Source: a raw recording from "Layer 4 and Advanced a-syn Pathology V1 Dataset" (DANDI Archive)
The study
Alpha-synuclein preformed fibrils, which seed Lewy-like aggregates, were injected into mouse primary visual cortex (V1), and neuronal calcium was later imaged there in live mice. The files do not say whether this mouse received fibrils or was a control.

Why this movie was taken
It is one of many recordings collected to follow V1 activity at a late stage, here 13 months after injection. Two-photon imaging of a Thy1-jRGECO1a mouse; this red calcium indicator in excitatory neurons brightens when they fire and does not label aggregates. The run is labelled DG, read as drifting gratings; stimulus times are not stored. Left: fluorescence. Right: the same field as dF/F above each pixel's 30th percentile in the clip, black 0% to white +57%; fine speckle is noise and embossed edges are tissue motion. Raw frames 476-1075 of 1500 (10 per second), 4 averaged per frame: 150 frames, 0 to 59.6 s of clip time, 0.4 s apart. Frames were rigidly aligned (largest shift 4 px) and smoothed in time and space, so single spikes cannot be resolved. Bleaching was not corrected. No scale; orientation may be rotated or mirrored. The recording was not chosen for its content and may be uneventful.

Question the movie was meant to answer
Which cells or regions in this field, if any, change in calcium signal during the visual stimulation run, when, and how can this be told from motion and noise?

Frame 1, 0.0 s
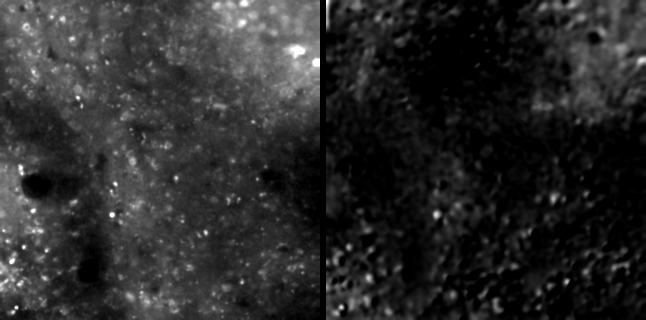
This is a living patch of mouse V1, where excitatory neurons carrying jRGECO1a receive visual input relayed from the thalamus and from neighbouring cortical cells. When a neuron spikes, voltage-gated channels admit calcium, which binds the indicator and brightens it; pumps and buffers then bring calcium back down over hundreds of milliseconds. V1 neurons typically prefer particular orientations, so drifting gratings should recruit different cells in turn. The recording asks whether such responses persist 13 months after injection, though this mouse's treatment is unknown.

Some somata appear as small rings, as expected when the indicator fills cytoplasm but spares the nucleus. Dark round gaps and bands are probably blood vessels and their shadows. The many fixed bright puncta need not be active: in other work jRGECO1a accumulates in lysosomes, and aged neurons hold autofluorescent lipofuscin.

At this moment most of the field sits near its baseline. A diffuse region beside the brightest tissue is modestly elevated, possibly from shared neuropil activity, but a focus shift or uncorrected bleaching could also explain it. One compact spot near the central vessel shadow is a candidate active cell or process. Paired light and dark edges on the puncta-rich side suggest tissue displacement, so only a rise and decay confined to one cell would indicate firing.

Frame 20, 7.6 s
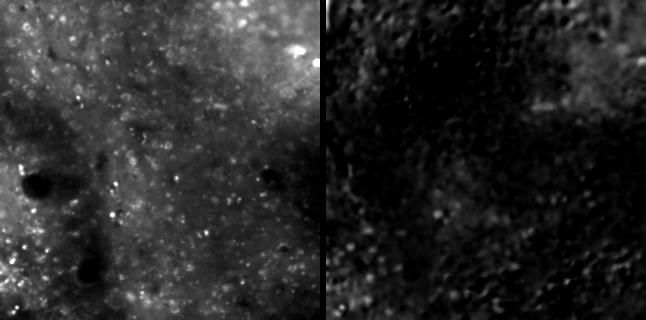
A small group of neurons or processes near the field's centre probably gives a brief, weak calcium transient at the end of this interval. A soft patch there starts to rise at 6.8 s, is about 20% above baseline at 7.2 s and is already falling at 7.6 s. It has no dark partner and the tissue around it holds still, so a few spikes followed by calcium clearance explain it better than displacement. A fainter round spot at 2.8 to 3.2 s is less certain, because the brain was moving then.

That movement is clearest between 2.4 and 4.0 s, when a bright crescent appears along one side of the large dark vessel profile and the embossing around the nearby puncta changes. A one-sided rim fits a small brain shift better than vessel constriction, which should brighten the whole border; breathing, locomotion or a slow focus change could be the cause.

The compact spot I called a candidate active cell now looks doubtful. It sits on a fixed bright punctum, has a dark partner, and dims only slightly over more than 7 s, far slower than jRGECO1a decays after a brief burst. It is more likely displaced lysosomal or lipofuscin material than a firing neuron.

The diffuse elevated region and the short bar at its margin also persist without a clear rise and fall. Sustained neuropil activity remains possible, but focal drift or bleaching explains such a steady offset as well.

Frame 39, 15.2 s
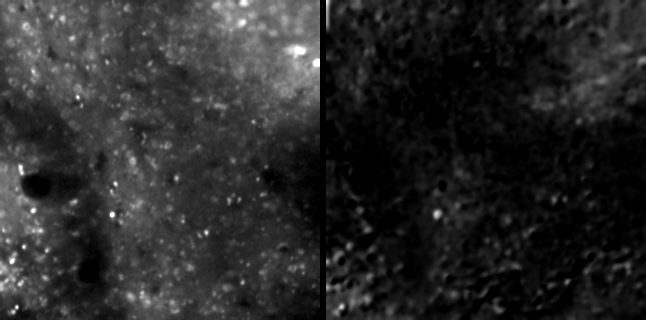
One neuron or process beside the narrow vessel gap near the field's centre gives a brief calcium transient. A compact spot there appears at 13.2 s, peaks at 13.6 s roughly 50% above baseline, is weaker at 14.0 s and has gone by 14.4 s, the time course expected of jRGECO1a after a short burst. It borders a vessel edge, but it has no dark partner and the tissue around it neither shifts nor brightens at that moment, so motion is a poor explanation.

Most other changes fit the brain moving through the focal plane. The compact punctum brightens at 8.8, 12.8 and 15.2 s, just when its neighbour goes dark, then weakens when that neighbour recovers. Puncta at slightly different depths would trade brightness this way; independent firing would not readily explain it. This revises my earlier reading of the punctum as slowly dimming, though it still looks like fixed material.

At 15.2 s, the short bar and the central diffuse elevation fade as puncta contrast changes, so focus probably contributes to both, although a fall in neuropil activity is not excluded.

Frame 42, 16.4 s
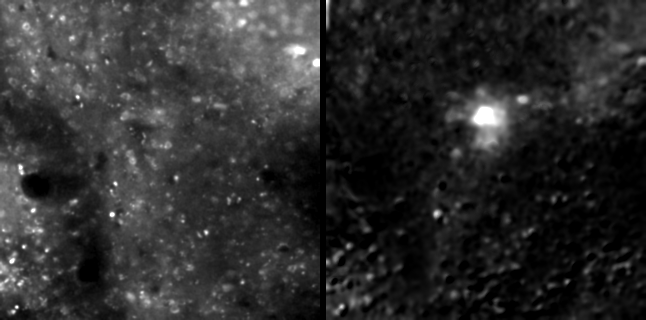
A local group of excitatory neurons or their processes has begun a strong calcium transient, far larger and wider than the brief spot at 13.6 s. This patch beside the narrow vessel gap is quiet at 15.6 s, rises at 16.0 s and exceeds the +57% display limit by 16.4 s. Such a rise fits calcium entering through voltage-gated channels faster than pumps remove it, probably during a burst of spikes, although smoothing blurs the true onset.

The bright core is wider than the ring-shaped somata, and a lobed halo surrounds it. Several co-active cells with their neuropil could produce this, as could one strongly firing neuron just out of focus. Small separate spots rise with it, probably neighbouring cells or dendrites crossing the plane.

Motion is a poor explanation, because the core has no dark partner and the fixed puncta nearby barely change. The decay is still to come, and a link to a grating cannot be tested without stimulus times.

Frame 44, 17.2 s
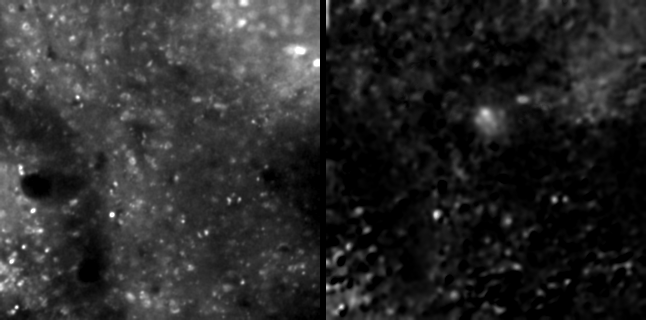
The active patch is now clearing its calcium, which completes the rise and fall expected of a burst of firing. The core still exceeds the display limit at 16.8 s, with the halo only slightly weaker. By 17.2 s the core has dropped to a dim oval glow and most of the lobes have vanished. Spiking has probably stopped or slowed, letting pumps and exchangers remove calcium from the cytoplasm so that it unbinds from jRGECO1a. A fall over several hundred milliseconds fits this indicator, but the puncta contrast also shifts at 17.2 s, so a focus change may have exaggerated the drop.

The halo fades together with the core, which fits neuropil around active cells or blur from one out-of-focus neuron, without separating them. The co-rising spot below the core fades with it. A second, compact spot lying between the core and the short bar peaks with the core, nearly 50% above baseline, and falls by about a third by 17.2 s. It is probably a neighbouring cell or process that fired in the same burst and is clearing its calcium a little more slowly. The short bar itself stays faint and takes no part.

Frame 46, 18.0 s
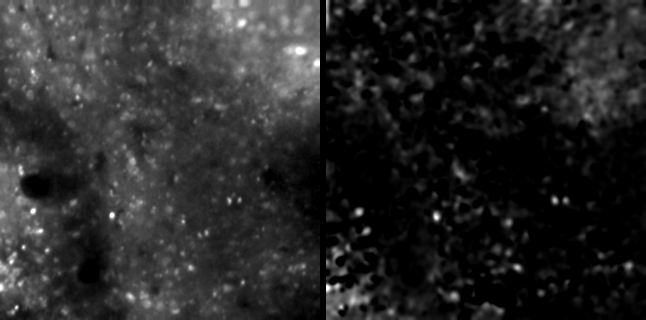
The active patch has now returned almost to baseline, so the neurons or processes behind it have cleared most of the calcium from their burst. The oval glow falls to a faint remnant by 17.6 s and cannot be told from background speckle at 18.0 s. From the first rise at 16.0 s, the event lasted a little under 2 s, plausible for jRGECO1a after a short spike train, with pumps and exchangers finishing the removal. No second burst follows.

The compact neighbouring spot that rose with the core has also lost most of its signal, which supports a shared burst, though a dim remnant is still visible. An oblique streak near the vessel gap strengthens slightly as the core disappears, so it is probably not part of the response. Fine texture also softens in the cell-rich tissue while dark-edged speckle increases, showing a focus change. That could account for the streak and the remnant, and may have hidden a weak calcium tail, though the core's steep rise still argues for firing.

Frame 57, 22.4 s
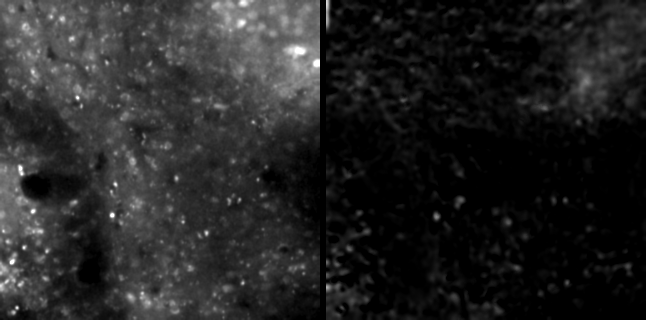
The neurons behind the earlier burst stay quiet, and no other cell gives a convincing calcium transient. What changes is probably the tissue depth being sampled: the dark-edged puncta pattern holds almost unchanged from 18.0 to 21.6 s, apart from a brief weakening at 20.0 s, then largely collapses by 22.4 s as somata and puncta look crisper.

The oblique streak, the paired puncta and the puncta-rich margin all fade together at 22.4 s. Cells firing independently would rarely switch off in step, so this supports the focus change suggested at 18.0 s, possibly from a several-second posture change or running bout. A spot below the streak strengthens by 19.6 s and persists, but its dark partner points to displacement.

No strong patch reappears as the pattern relaxes, which supports the earlier calcium having cleared rather than just moved out of focus. Beside the brightest tissue, the diffuse elevation persists with a soft brighter centre at 22.4 s. Neuropil or an out-of-focus cell could be starting to respond, but one frame cannot separate that from focus.

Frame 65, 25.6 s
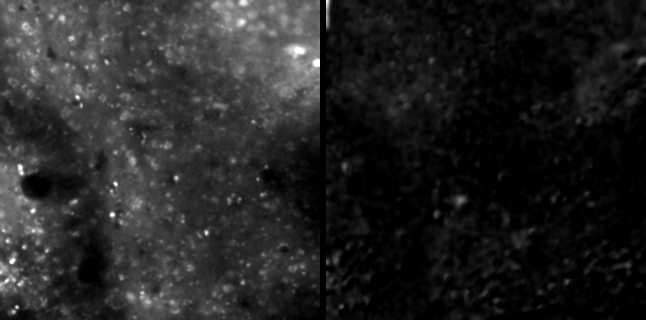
The soft brightening beside the brightest tissue does not develop into a clear neuronal response. Its centre persists at 22.8 s, then spreads out and weakens from 23.6 to 25.6 s, several times slower than the patch that cleared after 16.8 s. Neuropil, the dense mesh of axons and dendrites, can lose calcium gradually as shared input wanes. However, the cell-rich tissue on the opposite side and the lower tissue brighten faintly over the same seconds. A small tilt or depth shift could produce that exchange, so focus is at least as likely.

One compact spot near the central bright puncta stays elevated throughout, while its neighbour on a fixed punctum fades. It is the same spot that strengthened below the oblique streak at about 19 s, when the whole field lost focus, so slow refocusing of an underlying cell or process is likely. It has outlasted the sharpest part of that focus change and has no obvious dark partner now, so sustained firing holding calcium up is not excluded.

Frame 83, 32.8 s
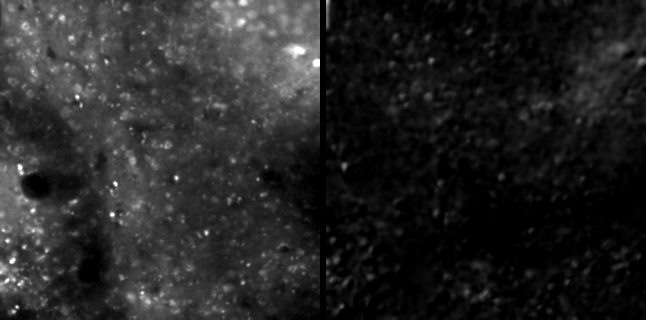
A soma-sized site near the central bright puncta gives a brief calcium transient. It is quiet at 27.6 s, begins to rise at 28.0 s, peaks about 35% above baseline at 28.4 s, remains bright at 28.8 s and is back to baseline by 29.6 s. The spot is round and has no dark partner, and the surrounding tissue neither shifts nor loses focus, so one neuron firing a short burst is the best explanation. A small pair of spots beside it brightens about 0.8 s earlier and fades as it peaks; these may be other cells or processes active just before it. A weaker round spot lower in the field, about 20% up at 32.4 to 32.8 s, is another possible brief response.

The compact spot discussed at 25.6 s loses its signal at about the same time, weakening by 26.8 s and disappearing by 28.4 s. Having stayed bright for seconds, it fits a structure drifting out of focus at least as well as a neuron ending sustained firing.

The diffuse elevation beside the brightest tissue nearly vanishes by 28.0 s, then returns and strengthens from 30.4 to 32.8 s. Shared neuropil input could wax and wane like this, but a crescent reappears along the large vessel, and the short bar gains a dark lower edge at 30.4 s. Together these favour tissue movement as at least a contributor. No burst as large as the one at 16.4 s appears.

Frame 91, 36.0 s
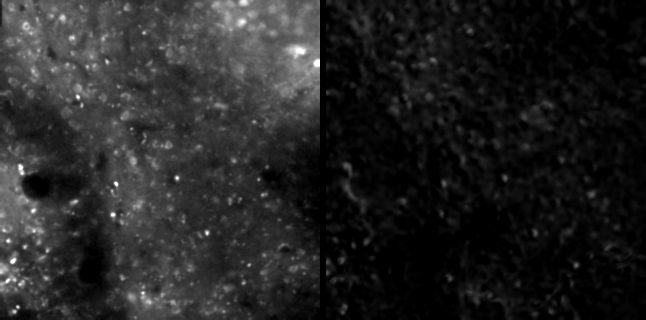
A small group of neurons or processes beside the short bar may be starting a weak calcium transient, but the tissue is moving at the same time. A patch below the bar is barely visible at 34.4 s, clearer at 34.8 s, strongest at 35.2 to 35.6 s and dimmer by 36.0 s. It fills an area rather than outlining an edge, and lacks a clear dark partner, so modest firing with calcium entry and early clearance is plausible. It is far dimmer than the burst of 16.4 s and lies apart from it. That earlier site stays flat, so different cells are involved if this is firing.

The diffuse elevation beside the brightest tissue holds until 34.4 s, weakens at 34.8 s and is almost gone by 35.6 s. The crescent along the large vessel and oblique embossing in the cell-rich tissue appear at 34.8 s, so a brain shift probably explains much of this loss. Waning neuropil input could contribute, and refocusing could also produce the new patch.

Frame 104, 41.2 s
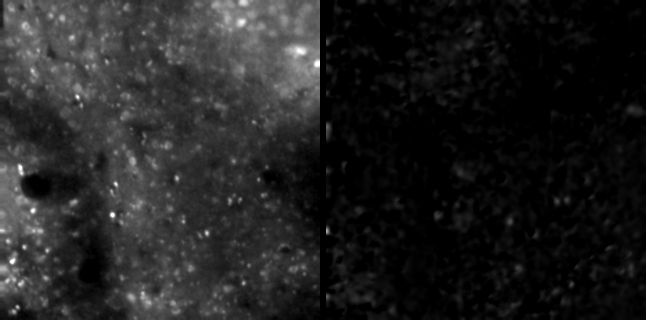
The weak patch below the short bar fades by 36.8 s and is indistinguishable from background by 37.6 s. Its neurons or processes may have cleared a small calcium load, but the crescent along the large vessel fades over the same interval, so the fall does not separate firing from movement.

No cell then gives a convincing transient. In the cell-rich tissue, a soft soma-sized spot and a nearby punctum stay elevated from 36.0 to 40.4 s, then vanish together by 41.2 s as somatic rings and fine puncta blur. One neuron could sustain firing for seconds, but a shared disappearance fits tissue leaving the focal plane better. The embossing also turns from oblique to nearly horizontal by 40.4 s, suggesting that the brain is moving in a new direction before this larger focus change.

At 41.2 s, a faint oval glow appears near the field's centre and a soft spot at its margin. Either could be an out-of-focus cell beginning to fire, but both emerge as focus shifts, so neither yet counts as a response.

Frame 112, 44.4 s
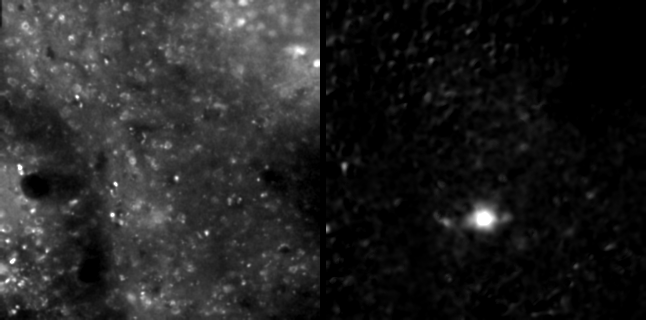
A compact group of excitatory neurons or processes near the central bright puncta has begun a strong calcium transient. The site is quiet at 42.8 s, rises at 43.2 s and exceeds the display limit from 43.6 to 44.4 s, so spiking is probably still bringing calcium in at least as fast as pumps remove it. Raw fluorescence gains a soft glow there without a crisp somatic ring, suggesting an out-of-focus neuron or several co-active cells with neuropil. The weak rise at 7.2 s overlapped this site, so some of the same cells may be firing again, now far more strongly.

Motion alone explains this poorly: the core has no dark partner and far outshines the embossing elsewhere. A side lobe rises with it, perhaps a dendrite or neighbour. The small spot on the opposite side brightens only at 44.0 to 44.4 s, after the core, so it may be a process or cell recruited slightly later; it lies among fixed puncta, so displacement could contribute there.

The oval glow and spot from 41.2 s strengthen at 41.6 s, then largely vanish by 42.4 s as the surrounding texture changes. Neither leads into this transient; the spot sits on a fixed punctum, so refocusing is likelier than firing.

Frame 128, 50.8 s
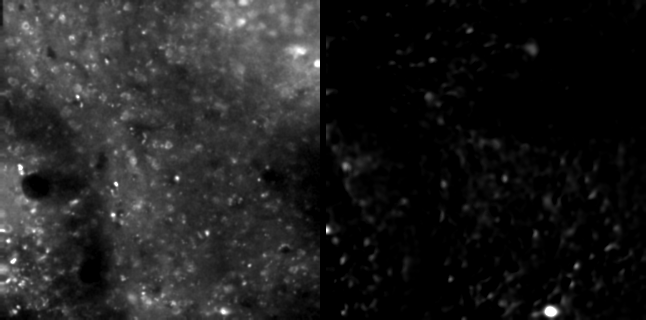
Another neuron or thick process, near the field's lower margin, has started a strong calcium transient after the earlier group cleared its own. The new site begins to brighten at 48.4 s, is already intense at 48.8 s, roughly 170% above baseline by 49.6 s, and still above the display limit at 50.8 s. Raw fluorescence gains a sharp, compact body there without a broad halo, beside a fixed punctum. Repeated spiking probably keeps calcium entering. The border makes motion harder to exclude, but neighbouring tissue and puncta change by only a few percent.

The group near the central puncta loses its side lobe by 45.6 s, then fades to a remnant at 47.6 s and near background by 48.8 s. This is slower than the 16.4 s burst, perhaps because of residual firing or a larger calcium load.

Other cells join in briefly. A compact spot between the field's centre and the lower margin rises by about a third at 50.0 to 50.4 s and is fading at 50.8 s, with no dark partner, so it probably reports a short burst. Weaker rises of about 20% come from the cell-rich tissue at 46.0 s, from the site of the 16.4 s burst at 46.8 s, and from near the dark tissue edge at 47.6 s; the brain was shifting then, so they are less certain. Different cells thus respond at different times, as gratings could produce, but spontaneous firing could too.

A faint soft spot beside the brightest tissue persists from about 46.4 s; focus may explain it.

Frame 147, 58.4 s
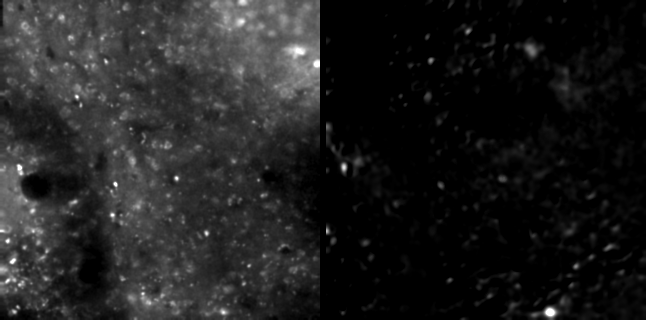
The compact body near the lower margin keeps an unusually prolonged calcium signal, but it is now slowly declining. It stays above the display limit through 58.4 s, about 10 s, which hides the change; raw fluorescence falls smoothly from roughly 170% above baseline at 50 s to about 100% at 58 s. The earlier bursts cleared within about 2 to 5 s, and the indicator itself is far faster, with half-decay of a fraction of a second in Thy1-jRGECO1a mice (PMC6181368). Calcium must therefore be held up, probably by continued but waning spiking, or by slow calcium clearance in this cell or process. A fixed body moved into the focal plane is less likely, because puncta and tissue around it did not change when it appeared and hold steady while it dims.

The soft spot beside the brightest tissue strengthens gradually until about 54.4 s, then holds, too slow for one short burst. Nearby, a diffuse elevation returns faintly at 56.0 s and builds by 58.4 s. Shared neuropil input could do this, but its earlier changes tracked movement, and the spot beside the large vessel sharpens with a dark partner over the same seconds. Slow drift therefore remains at least as likely for these two.

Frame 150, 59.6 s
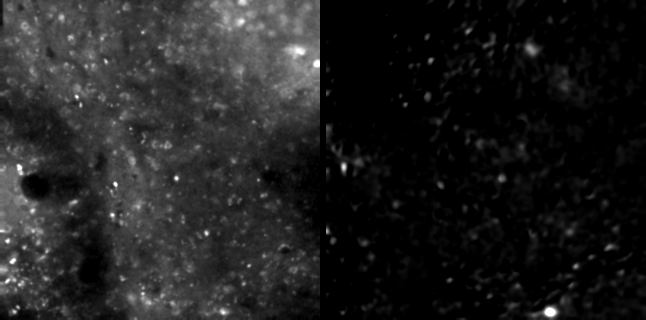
The compact body near the lower margin stops losing calcium signal and brightens slightly in these last 1.2 s. It stays above the display limit to the end, almost 11 s after it became intense, and its slow decline reverses from about 100% to 120% above baseline. Renewed spiking could do this, though a small drift cannot be excluded for so modest a change. No other neuron starts or ends a convincing transient.

The diffuse elevation beside the brightest tissue stops building and dims slightly, while the soft spot near it holds. A compact spot near the field's centre barely changes. Waning neuropil input or slow drift could explain the dimming.

Across the clip, strong firing is best supported at 16.0 to 18.0 s and from 43.2 s to about 48 s, where local patches rose steeply and cleared without dark partners. Brief compact transients at 13.6, 28.4 and 50.4 s are also well supported, and the lower-margin body probably reports prolonged high calcium. V1 excitatory activity therefore remains, but without stimulus times or treatment identity, neither visual tuning nor a fibril effect can be inferred.

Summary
Excitatory neurons in this V1 patch integrate thalamic and cortical input. Spiking admits calcium, jRGECO1a brightens, and pumps and buffers then restore the resting level. For most of the minute the tissue is quiet, with sparse local transients. The diffuse elevation beside the brightest tissue and many small spots changed along with puncta contrast, vessel-edge crescents or embossing, most strongly at 17.6 to 21.6 s and 41.6 s, so movement and focus probably contributed heavily to those.

Strong local firing is best supported twice. A patch near the narrow vessel gap rose at 16.0 s, passed the display limit by 16.4 s, was fading at 17.2 s and was near baseline at 18.0 s; a compact neighbour rose and fell with it. A second patch, near the central puncta, rose at 43.2 s, was still above the limit at 44.4 s and had nearly cleared by 47.6 to 48.8 s. Three compact sites gave shorter transients, each lasting about a second, at 13.6, 28.4 and 50.4 s. A compact body near the lower margin rose steeply from 48.4 s, then declined slowly by about 40% until 58 s and recovered slightly before the end. Weaker rises, including 7.2 s and the patch below the short bar at 34.8 to 36.0 s, are less certain.

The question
The movie answers it largely. Two local patches change convincingly, at 16.0 to 18.0 s and from 43.2 to about 48 s (frames at 16.4, 17.2 and 44.4 s), and three compact sites do so briefly. Each rises steeply, falls back, lacks a dark partner and far exceeds the speckle around it. Displacement instead gives paired light and dark edges, or shared changes across many puncta. Outside the large focus shifts, local brightenings of 20% or more had no equally large local dimmings, as calcium signals but not motion or noise would predict. The lower-margin body (48.4 to 59.6 s) is probably also calcium, because its surroundings barely changed, though its full decay was not recorded. Without stimulus times, no site can be tied to a grating. Each of the two strong sites also shows one much weaker brief rise at another time (7.2 s at the second, 46.8 s at the first), too little to show repeated responses. The 30th-percentile baseline would also hide steadily active cells. No fibril effect can be judged.

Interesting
1. Both strong transients have cores wider than the ring-shaped somata, with a halo or side lobes, whereas the brief events are compact. Several neighbours and their neuropil may fire together, or one neuron may lie out of focus. Confidence is high for the shape, low for the cause. Fast volumetric imaging with cell-by-cell neuropil correction could separate these.

2. The lower-margin body stays bright for almost 11 s, falling only slowly, far longer than jRGECO1a's own decay. Prolonged firing or slow calcium clearance in an aged neuron or process would explain it; a fixed body held in focus is less likely. Confidence is moderate that it is calcium, low for the cause. Longer recording, unclipped traces and a calcium-independent structural marker would test it.

3. Bright puncta crowd the tissue near the large vessel but are sparser elsewhere. They may be lysosomal indicator or lipofuscin, so local differences in ageing or expression are possible. Confidence is moderate for the uneven distribution, low for its cause. Emission spectra, LAMP1 staining and indicator-negative littermates would help; phospho-synuclein staining could test any link to aggregates.

